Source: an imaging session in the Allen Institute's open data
# As a mouse tires of a visual task, VIP cells in area LM lose most of their response to missing pictures while those in V1 carry on

After half an hour of doing a task well, this mouse began to falter, and at 35 minutes she stopped working. She kept running and her pupil stayed wide, but she let 64 chances of a reward go by in a row. Early on, VIP interneurons in two neighbouring visual areas had both responded strongly when an expected picture failed to appear. The cells in the primary visual cortex (V1) kept doing so all hour. Those in the lateromedial area (LM) faded as she faltered, barely responded while she had quit, and never regained their early strength.

Studies that pooled many mice on this task found little difference in VIP responses between V1 and higher visual areas (Garrett et al., 2020; Najafi et al., 2025). In this one animal, with one site in each of four areas recorded at once, the differences were large. VIP cells in V1 followed the rhythm of the screen closely. Those in the higher areas responded less to a missing picture and more to a change of picture.

## The cells and the experiment

VIP cells are inhibitory neurons named for the vasoactive intestinal peptide they make. Other work has shown that they mainly inhibit somatostatin (SST) interneurons, which in turn inhibit the dendrites of pyramidal cells. Active VIP cells can therefore make a patch of cortex more responsive. SST cells inhibit them back, and strong visual contrast favours the SST side (Millman et al., 2020). Novel pictures excite VIP cells, whereas familiar pictures suppress them and leave them to ramp up in the gaps (Garrett et al., 2020).

The mouse was a five-month-old female whose VIP cells made the calcium indicator GCaMP6f. Two-photon imaging followed 70 cells about 11 times a second: 21 in V1, 23 in LM, 12 in the anterolateral area (AL) and 14 in the anteromedial area (AM). Each area was sampled at roughly 170 and 270 µm deep. Response sizes below are percentages of a cell's resting fluorescence, and "firing" is inferred from that signal.

For an hour, one of eight natural pictures flashed for 250 ms every 750 ms, with grey in between. Licking when the picture changed earned water. On 169 occasions a flash was omitted. Five minutes of grey screen came before and after the task, and a 30-second film, shown ten times, ended the session. The mouse ran for 95% of the task.

These pictures had been introduced as a novel set, but she had now met them in five earlier sessions, and her VIP cells treated them as familiar. Of the 47 cells locked to the flash rhythm, every one fired most in the grey gap.

## LM's omission response fades as the mouse falters

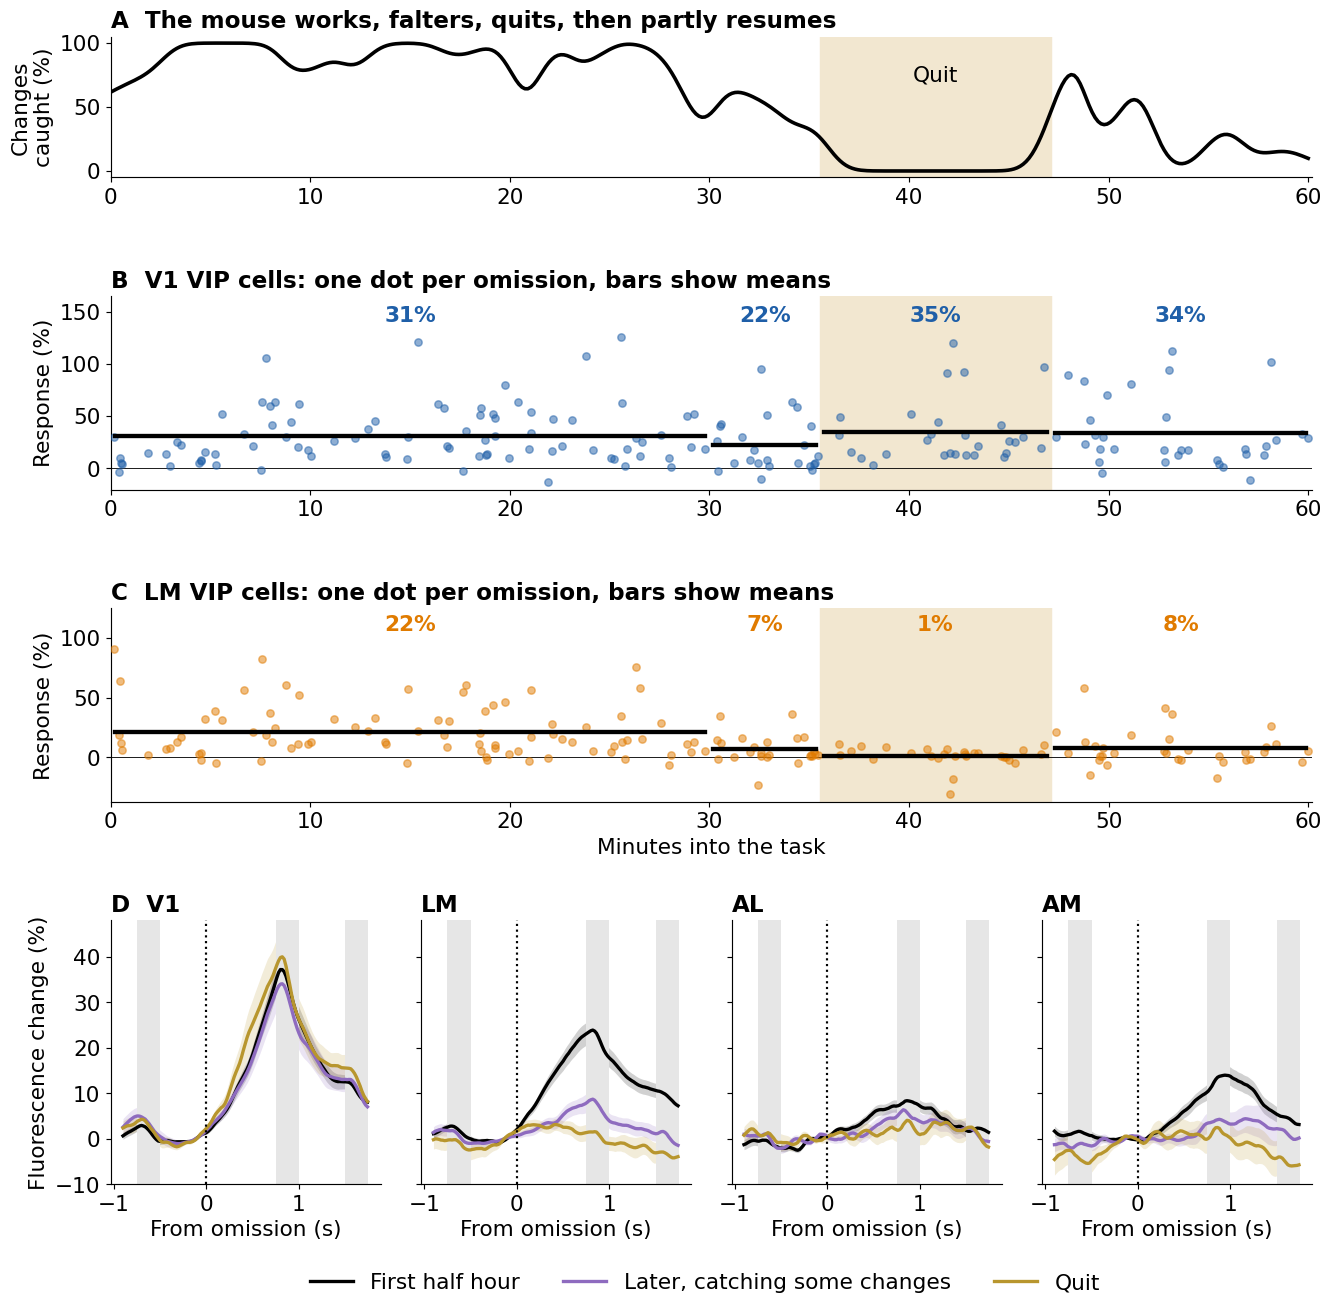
In the first half hour the mouse caught 98 of 115 changes, and in the next five and a half minutes 17 of 32. Between minutes 35.5 and 47 she caught none, and afterwards she caught 20 of 66 (panel A). The quitting spell was not drowsiness. She ran faster than in the first half hour, 33 against 24 cm/s, and her pupil, which widened through most of the hour, was 13% wider.

In the first half hour, an omission raised fluorescence by 31% in V1 and 22% in LM. While she had quit, it raised fluorescence by 35% in V1 and 1% in LM (panels B and C; 84 and 28 omissions; p < 0.000001 for the fall in LM). Panel D shows the time course, with pictures as grey bars. All 23 LM cells declined, against 9 of the 21 V1 cells. AM fell from 10% to 1% (p = 0.02) and AL from 7% to 2% (p = 0.07).

Most of the fall in LM came before she quit. It set in at around minute 28, when her performance first slipped, and the response was down to 7% while she was still catching half the changes. When she partly resumed, LM recovered to just 8%, which is not a reliable gain (p = 0.2).

Movement does not explain the loss. With the mouse running and not licking, LM still fell from 26% to 4%. The focus did drift, more in LM than in V1, but the cells stayed in view. The 11 LM cells whose resting brightness held steady lost the response too, and at the end of the session LM cells doubled their fluorescence when the film began.

The cause is less certain than the effect, because the mouse quit only once, late in the hour. Across the whole task, the LM response did track her recent success after allowing for elapsed time, running and pupil size (p = 0.001). But by that measure V1 showed an equally steep, though noisier, trend (p = 0.03). The clear difference between the areas is that LM declined over the hour and V1 did not. Satiety, rising arousal and an hour of repeated pictures remain possible causes alongside lost attention.

My guess is that a gap in the pictures lifts inhibition from VIP cells in both areas, and that they then need excitation to fire. V1 cells may get enough in any running mouse. LM cells may rely on an input that wanes with her motivation.

## Beyond V1, omission responses shrink and change responses grow

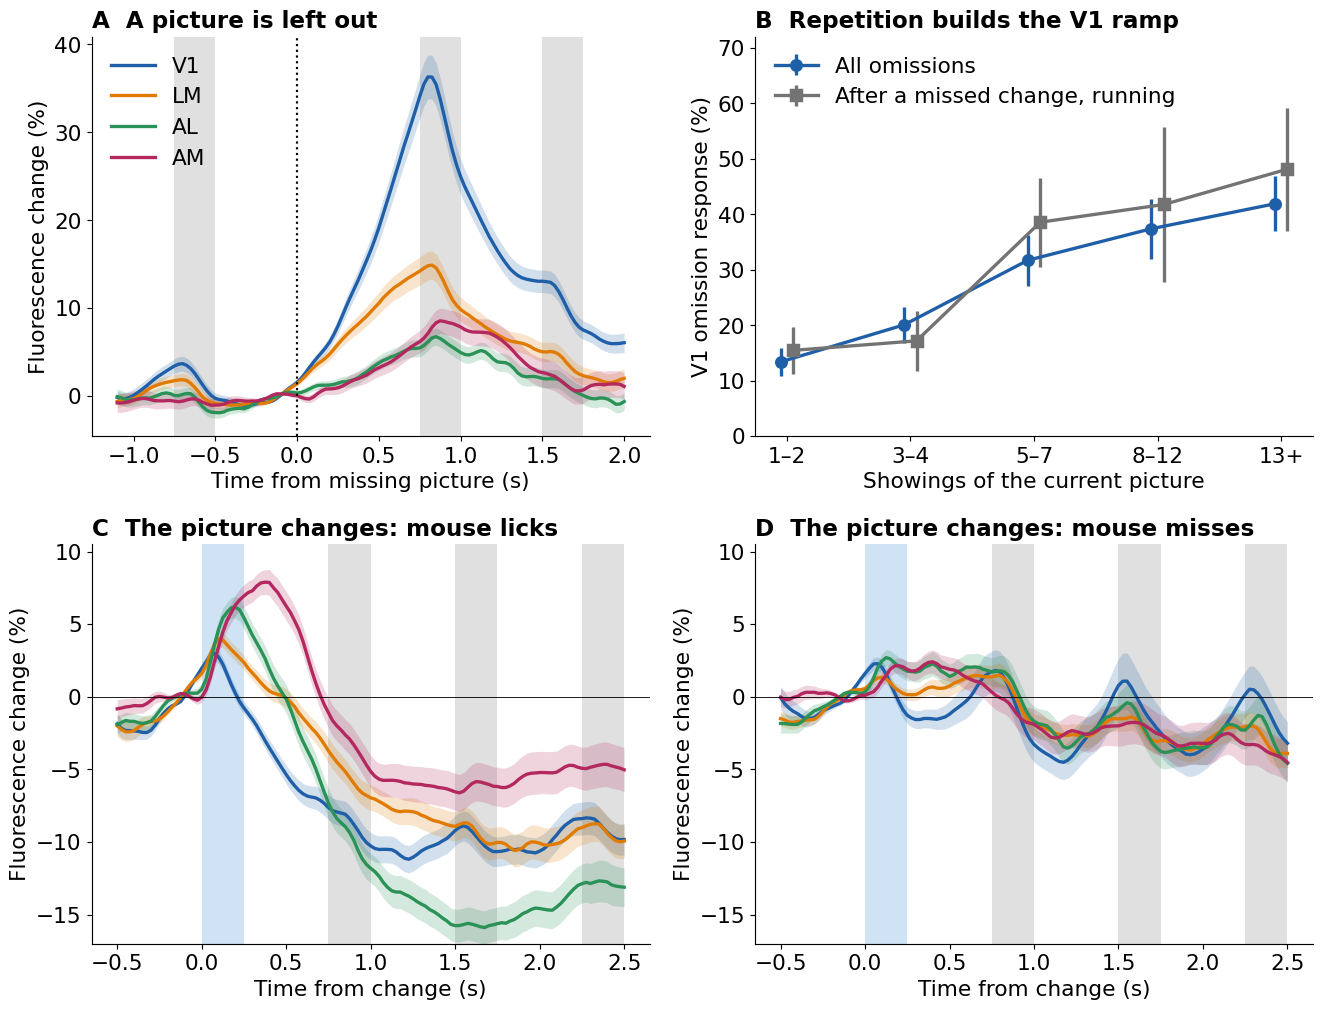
Over the whole task, omissions excited all 21 V1 cells, 20 of 23 in LM, 6 of 12 in AL and 8 of 14 in AM. The mean responses were 31%, 14%, 6% and 6% (panel A). A minority of strong cells lifted these means, and the median cell gave 21%, 5%, 2% and 2%. Firing in V1 climbed about elevenfold through the empty interval, then fell by four-fifths within about 150 ms of the next picture. Ordinary flashes showed the same ordering. Firing swung 14-fold over each flash cycle in V1, 10-fold in LM, 3-fold in AL and only 1.5-fold in AM.

A change of picture gave smaller responses, in the reverse order. In the first half second, a new picture raised fluorescence above that for a repeat by 0.5% in V1, 2.2% in LM, 3.7% in AL and 4.9% in AM. Much of this came from eight cells with change responses above 5%, seven of which lay in AL or AM. Cells with stronger omission responses tended to have weaker change responses (rank correlation −0.38), although 29 cells had some of each. Depth followed no common rule: omission responses were larger in the upper plane in three areas and in the lower plane in AL.

The change response in AL and AM was half grown by about 0.1 s, well before the typical lick at 0.46 s. It survived when the mouse missed the change (panel D), so it is partly sensory. AM also reflected what she did. Its response was 7.3% for caught changes, 2.3% for missed ones and 2.6% when she licked at an unchanged picture. The difference between caught and missed changes held within each half hour, but misses came in spells, so it may reflect her general state as much as each decision.

One possible explanation is a shifting balance of inputs. In V1 each picture may recruit enough inhibition to silence VIP cells. If that inhibition is weaker further along the visual pathway, the extra excitation from a new picture would show through. Each area was sampled at only one site, however, so the part of the screen that each site viewed could also contribute.

## The V1 ramp remembers the preceding pictures

Omissions looked identical on the screen, yet the V1 response ranged from 4% to 66% between its 10th and 90th percentiles. Part of that spread came from recent history. After one or two showings of a picture, an omission evoked 13%. After eight or more it evoked 40% (panel B above). This was more than recovery from a reward. The same growth, from about 16% to 45%, followed changes that the mouse ignored while she kept running.

The identity of the picture mattered too. The mean V1 response ran from 12% after one picture to 44% after another (p = 0.005). Even so, the whole population's rise during a single omission identified the preceding picture only 18% of the time, against the 12.5% of chance. The levels the cells reached did better, at 33%, but they already carried that information before the omission began.

A response that grows with repetition could be a strengthening expectation being violated. It could equally come from adaptation: as a picture repeats, the inhibition it drives may fade sooner, freeing VIP cells earlier in the gap. Electrical recordings in this task favour an after-effect of the last picture, since cortical firing ramps straight through the moment of omission, although those mixed populations showed no growth with repetition (Nitzan and Buzsáki, 2025). This session cannot decide between the two.

The mouse herself was sensitive to the gaps. While working, she licked at 41% of pictures that followed an omission, against 9% of ordinary repeats. But in none of the four areas did a larger VIP ramp reliably predict which of about 50 omissions would fool her. In AL the ramp was, if anything, smaller before those licks.

## Stopping to drink quiets the population

After a caught change, the brief excitation gave way to a long trough (panel C above). Firing over the next two seconds or so fell by 85% in V1, 77% in LM, 58% in AL and 25% in AM. Fluorescence fell reliably in 55 of the 70 cells and rose in only four. The population took about seven seconds to recover.

This contrasts with mice first learning an auditory task, in which reward excites most VIP cells across the cortex (Szadai et al., 2022). Here the reward was thoroughly expected, and the mouse braked from about 25 to 5 cm/s to drink. Running is known to drive VIP cells, and stopping probably accounts for most of the trough. On 44 occasions she stopped without licking or reward, and firing fell by 75% in V1, 54% in LM and 75% in AL. After both kinds of stop, the cells stayed subdued for a few seconds once she was running again. Only AM differed, becoming more active during the unrewarded stops.

Missed changes were followed by a shallower dip, which might suggest that a new picture is itself suppressive. Against repeats with matched running and no omission nearby, that dip was only about 2% and not reliable (p = 0.09).

## Cells that signal omissions also prefer a blank screen

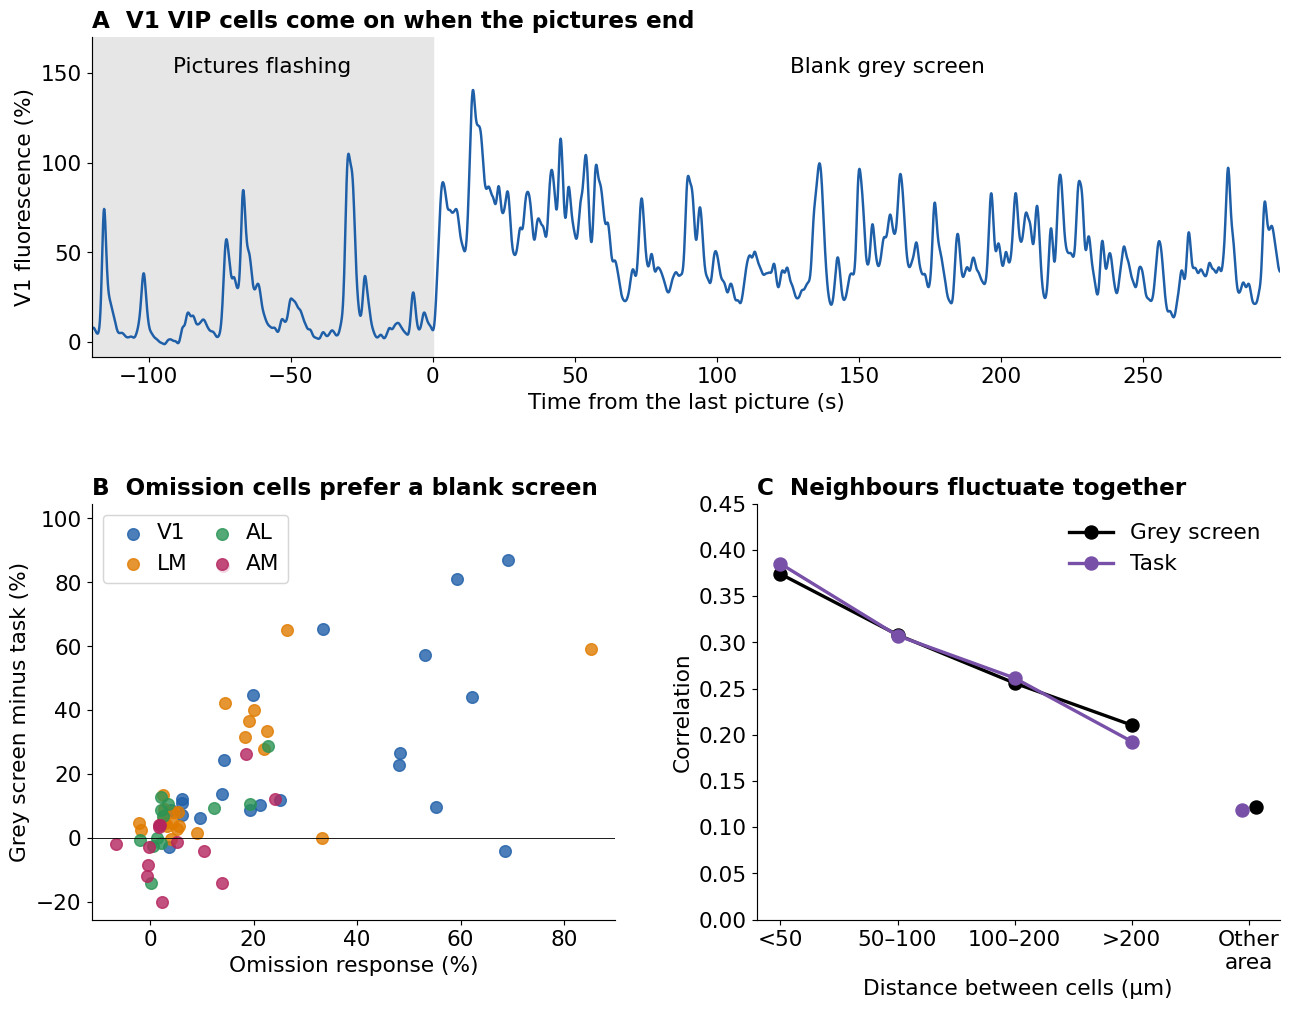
With nothing on the screen, most VIP cells in V1 and LM fired more than during the task: on average 2.3 times as much in V1 and 3.1 times in LM. In AL and AM the average rose 1.4-fold, but no more than half the cells fired more. When the last picture went off, V1 fluorescence rose from an average of 16% in the preceding minute to 77% in the following one. It then stayed near 46%, with recurring waves (panel A). The mouse also sped up at that moment, from 29 to 38 cm/s.

The cells that gained most from a blank screen were the ones with the largest omission responses (rank correlation about 0.7, or 0.6 after allowing for each cell's overall signal size; panel B). By the end of an omission, V1 fluorescence stood about 45% above rest, much the level it held on the final grey screen. An omission therefore seems largely to uncover activity that these cells produce anyway in a running mouse, and that the stream of pictures holds down.

The blank periods also echoed the split between areas. From before the task to after it, firing doubled in V1, rising in 20 of 21 cells, though the mouse was also running faster. In LM the average fell by more than half. Five cells accounted for that fall, and the same five had supplied about 60% of LM's early omission response. They may have lost a general drive that acts even without pictures, but slow drift in focus weakens this comparison.

## Neighbouring cells share their fluctuations and their preferences

Large calcium transients were sparse. The median cell produced 1.6 a minute, with a range from 0.03 to 4.6. A typical transient reached 80% and lasted 1.3 s at half height, and the intervals between them were somewhat more irregular than those of random events. Cells also tended to be active together. In the busiest 1% of task moments, at least 29% of cells were active, where independent cells would have reached 13%.

This sharing was strongest locally (panel C). On the grey screen, cells less than 50 µm apart, nearly all of them in V1 or LM, had a correlation of 0.38. It fell to 0.21 beyond 200 µm and to 0.12 between areas. Cells about 100 µm apart in depth within an area correlated at 0.22. The task gave almost the same curve. Within a plane, the pairs that fluctuated together on the grey screen also did so in the task, beyond what pictures and behaviour explained (correlation 0.70 across pairs). The fall with distance weakened but remained when all the surrounding background glow was discounted.

Neighbours also shared tastes. Although the pictures mostly suppressed them, 65 of the 70 cells held different levels of activity in the gaps between different pictures. Averaged over a run of repeats, the population identified the picture in 81% of held-out runs, or 45% from inferred firing alone. Preferences correlated at about 0.2 between cells at the same site and below 0.1 between areas. V1 favoured one picture, LM and AL a second, and AM a third.

VIP cells here therefore carry local visual information as well as any cortex-wide signal. The likely reason is that nearby cells draw on the same pyramidal and SST neighbours, which respond to the same part of the scene.

## The three largest surges swept all four areas

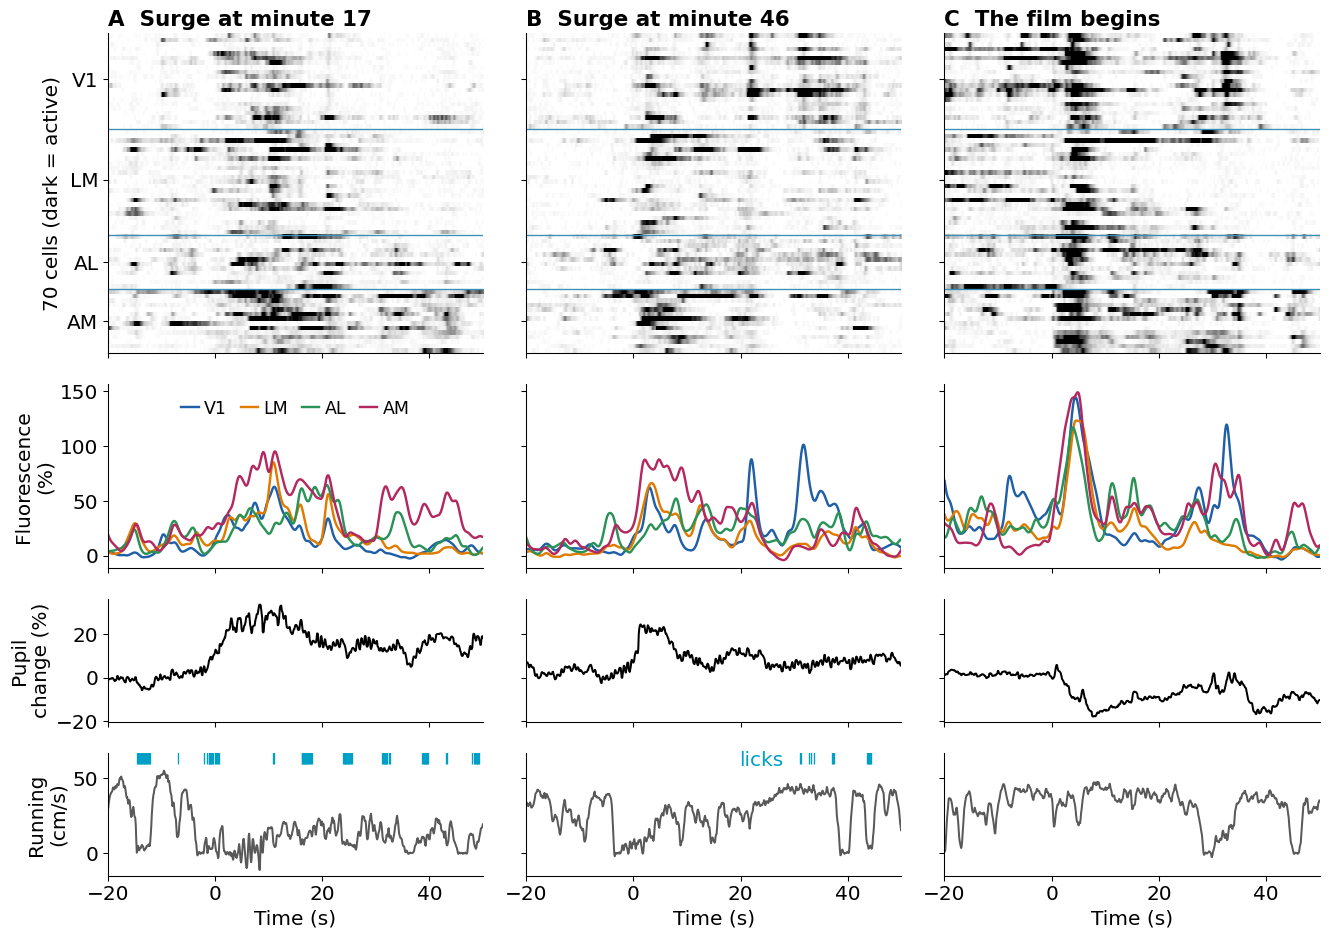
Twice during the task the pupil abruptly widened, by 34% and by 25% at its peak (panels A and B). These were by far the largest dilations of the hour, and they coincided with its two largest sustained bursts of VIP activity. Mean fluorescence rose from about 12% to 43% for ten seconds or more, although other bursts reached up to 38% with little change in the pupil. AM led in size both times, at 68% and 76%. Her eye swung to one side and her running slowed during both, from 26 to 7 and from 29 to 18 cm/s, so locomotion was not the drive. What provoked them is unknown.

The second surge came near the end of the quitting spell. About 30 seconds later the mouse began to lick again, and within 45 seconds she earned her first reward in over eleven minutes. One such coincidence cannot show a cause.

The largest surge of all came when the film began (panel C). Between two and seven seconds into the first showing, the population averaged 106%. The same scenes evoked 16% on the nine later showings, or 22% on the four in which she still ran fast, and 56 of the 70 cells responded most to the first. Running barely changed as the film began and the pupil narrowed, probably in response to the film's light. The cells seem to have responded to the start of something after five blank minutes, more than to the scenes themselves.

Stimulating the basal forebrain activates VIP cells through nicotinic acetylcholine receptors (Alitto and Dan, 2013), so a broadcast of acetylcholine is a plausible source for these surges. It was not measured here. So close a tie to the pupil was also exceptional. Over the task as a whole, running, pupil, licking and brain motion together predicted only 4% of the median cell's variance, and 12% with the pictures added. The behavioural share was highest in AM, at 11%, against 3% in V1.

## What this suggests about the circuit

In this mouse, VIP cells seem to combine three influences: local suppression by familiar pictures, a background drive that shows when the pictures pause and she is running, and rare surges shared across areas. The mixture differed from place to place, with the pictures counting for most in V1 and the animal's behaviour counting for more in AM. If VIP cells disinhibit their neighbours here as they do elsewhere, then a missing picture primed V1 for the next one all hour, and primed LM mainly in the first half, while the mouse worked well. Testing that, and telling motivation from the passage of time, would take recordings of SST and pyramidal cells as well, in mice that quit and resume many times.

